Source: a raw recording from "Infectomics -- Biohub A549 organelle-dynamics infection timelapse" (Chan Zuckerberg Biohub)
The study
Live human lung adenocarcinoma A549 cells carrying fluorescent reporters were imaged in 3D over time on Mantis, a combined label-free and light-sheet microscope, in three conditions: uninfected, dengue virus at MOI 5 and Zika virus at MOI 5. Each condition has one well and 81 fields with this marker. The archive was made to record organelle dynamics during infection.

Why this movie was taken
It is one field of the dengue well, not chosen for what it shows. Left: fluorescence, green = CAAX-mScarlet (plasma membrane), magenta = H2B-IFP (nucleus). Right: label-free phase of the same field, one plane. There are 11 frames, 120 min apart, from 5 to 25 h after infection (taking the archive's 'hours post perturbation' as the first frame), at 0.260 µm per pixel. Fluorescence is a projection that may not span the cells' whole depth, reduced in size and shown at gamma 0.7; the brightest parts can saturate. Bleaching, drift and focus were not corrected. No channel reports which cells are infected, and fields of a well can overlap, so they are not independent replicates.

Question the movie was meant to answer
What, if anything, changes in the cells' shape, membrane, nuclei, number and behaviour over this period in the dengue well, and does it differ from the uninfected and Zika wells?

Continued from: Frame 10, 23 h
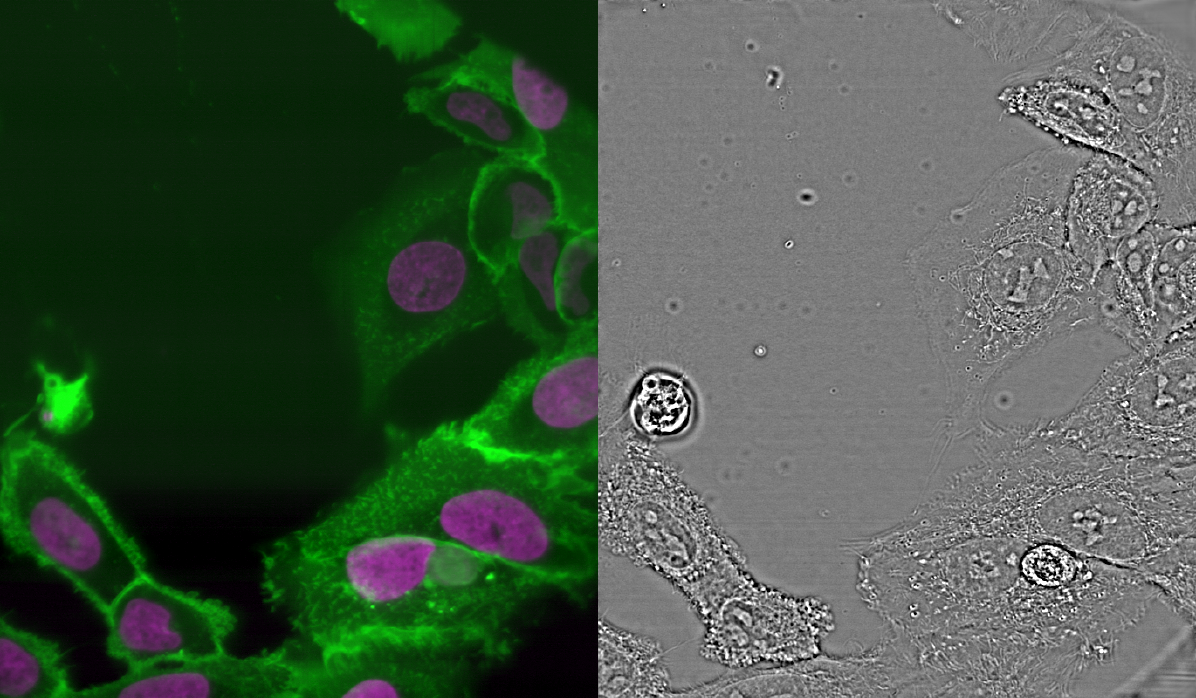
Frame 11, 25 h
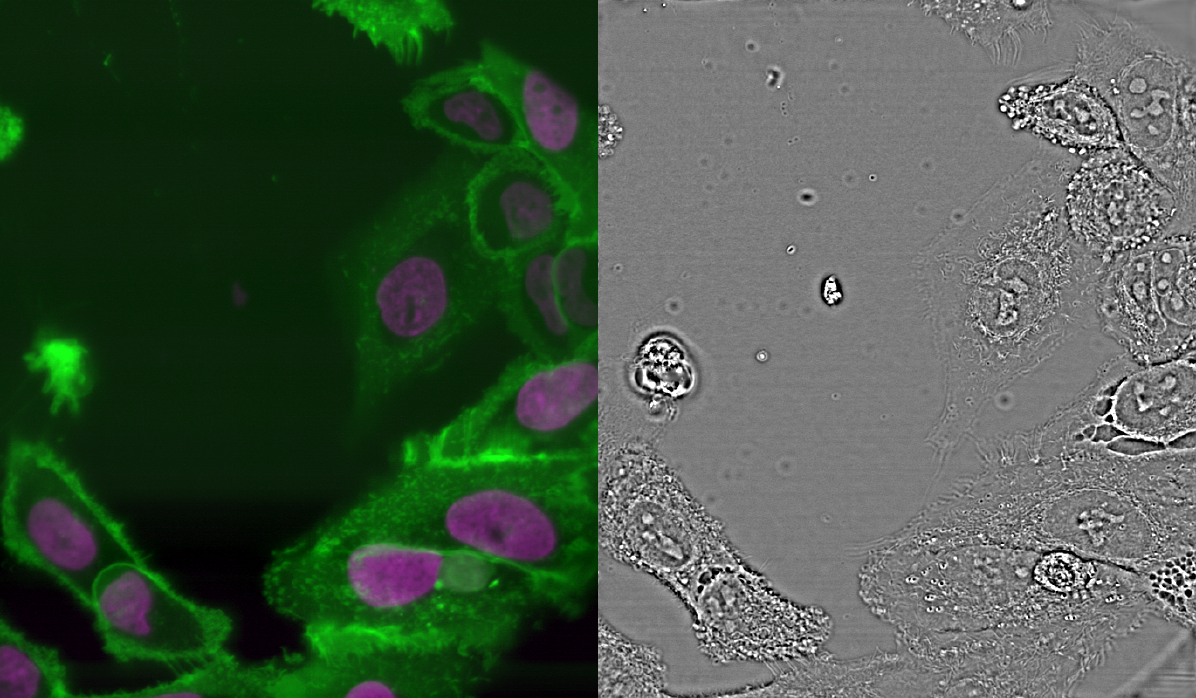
Vacuoles have opened in some living cells within 2 h. Smooth, rounded spaces, absent at 23 h, surround the nucleus of the cell above the large cell, and a honeycomb of them fills part of a cell at the lower right edge. They lie within the cytoplasm around the nucleus and no sharp CAAX line bounds them, so they are probably swollen internal compartments, not gaps at loosened contacts like those at 7 h. A smaller cap of dark spaces beside the daughter's nucleus could be either. Zika virus can swell the ER into such vacuoles in other work (PMC6971992). Two uninfected fields show none at 25 h while another dengue field holds a honeycombed cell, so a link to infection is plausible, but no marker shows that these cells are infected.

The dying cell beside the lower left pair is fragmenting, strengthening the case for apoptosis. Its strand toward the pair has thinned to faint threads, phase shows the rounded body split into refractile lobes, its CAAX-rich membrane has formed blunt projections, and it has no distinct H2B left. A small, refractile body with weak H2B has appeared on bare substrate, possibly a chromatin-bearing fragment, though its origin is unknown.

The daughter now bulges into the upper cell along a rounded junction, so the pair stays adherent beside the death. The host's granular sphere persists, so digestion remains incomplete.

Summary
A549 cells balance substrate adhesion, cell contacts and actin-driven protrusion, so small groups can break up and rejoin. From 7 to 11 h the lower group loosened as the oval-nucleus cell crawled away; by 19 h it had broadened and joined the upper group. Division continued: an upper-group cell rounded up at 9 h, had divided by 11 h and its daughters had respread by 13 h. A lower-left cell was probably in anaphase at 19 h, with one daughter visible at 21 h.

A host cell already enclosed a rounded cell at 5 h. The compartment swelled at 11 h, then contracted; its H2B condensed by 15 h, dispersed into a pale disc at 17–19 h and faded slowly, while a granular body persisted to 25 h. This probably records death and digestion inside a surviving host, whose nucleus regained a smooth, rounded outline. A neighbour retracted by 21 h, leaving only small H2B spots, and a rounded body there, probably that cell, appeared to be dying at 23–25 h. Cytoplasmic vacuoles appeared in at least two cells between 23 and 25 h.

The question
Cells reshaped, migrated and remade contacts throughout. Mitosis proceeded early (9–13 h) and probably late (19–21 h), most nuclei stayed intact, and there was no widespread rounding or loss of adhesion. Cells crossed the field's edges, so net number is unreliable. The late changes are one probable death (21–25 h) and the vacuoles at 25 h. The engulfed cell was already present at 5 h, making late viral damage an unlikely origin.

A small comparison suggests a late difference from uninfected cells. Strongly refractile material, mostly dying, vacuolated or granular cells, covered 1.9% of this field at 25 h, 2.2% of an overlapping field and 6.3% of another dengue field, which also held fragmenting cells and a honeycombed cell. It covered 6.2% of one Zika field, where cells were also breaking up, but 0.1% or less of two uninfected fields, which were densely covered and showed no vacuolated or fragmenting cells at 25 h, although they held some granular bodies earlier and a little debris. Mitoses occurred in all three wells. This fits virus-linked injury near 25 h, and death did not separate dengue from Zika. With one well per condition, few fields, different cell densities and no infection marker, it is a lead and not proof.

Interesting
1. The engulfed cell's nucleus lost its form before its granular body shrank much: H2B went from a compact ring at 15 h to a diffuse disc at 17 h, and CAAX signal also became diffuse inside the body and stayed. Membranes and nucleus may break down early while reporter protein lingers; red fluorescent proteins resist lysosomal proteases better than GFP does (PMC9385206), and entotic vacuoles acidify as the inner cell dies (PMC7822940). Autofluorescence could explain part of the residue. Confidence is moderate for digestion and low for its order. Lysosome and DNA dyes, with V-ATPase inhibition, would test this; earlier imaging would separate entosis from uptake of a dying cell.

2. The host nucleus was a crescent at 9–11 h, a bean at 15 h and convex by 21 h, with one side still flattened against the sphere. It probably deformed under pressure and recovered without visible rupture. Confidence is high for the shape change, moderate for pressure. Lamin imaging and a nuclear-leakage reporter could test mechanics and envelope integrity.

3. Rounded spaces around one nucleus and a honeycomb in another cell appeared together between 23 and 25 h. An overlapping field shows both encircling the nucleus, so they are probably swollen ER or endosomes, as reported for Zika (PMC6971992). None was seen in two uninfected fields, and no honeycomb was seen in the one Zika field. Confidence that they are vacuoles is high, and that they are viral, low to moderate. Z-stacks with ER and endosome markers, then dengue NS3 staining and blinded counts across all three wells, would test this.

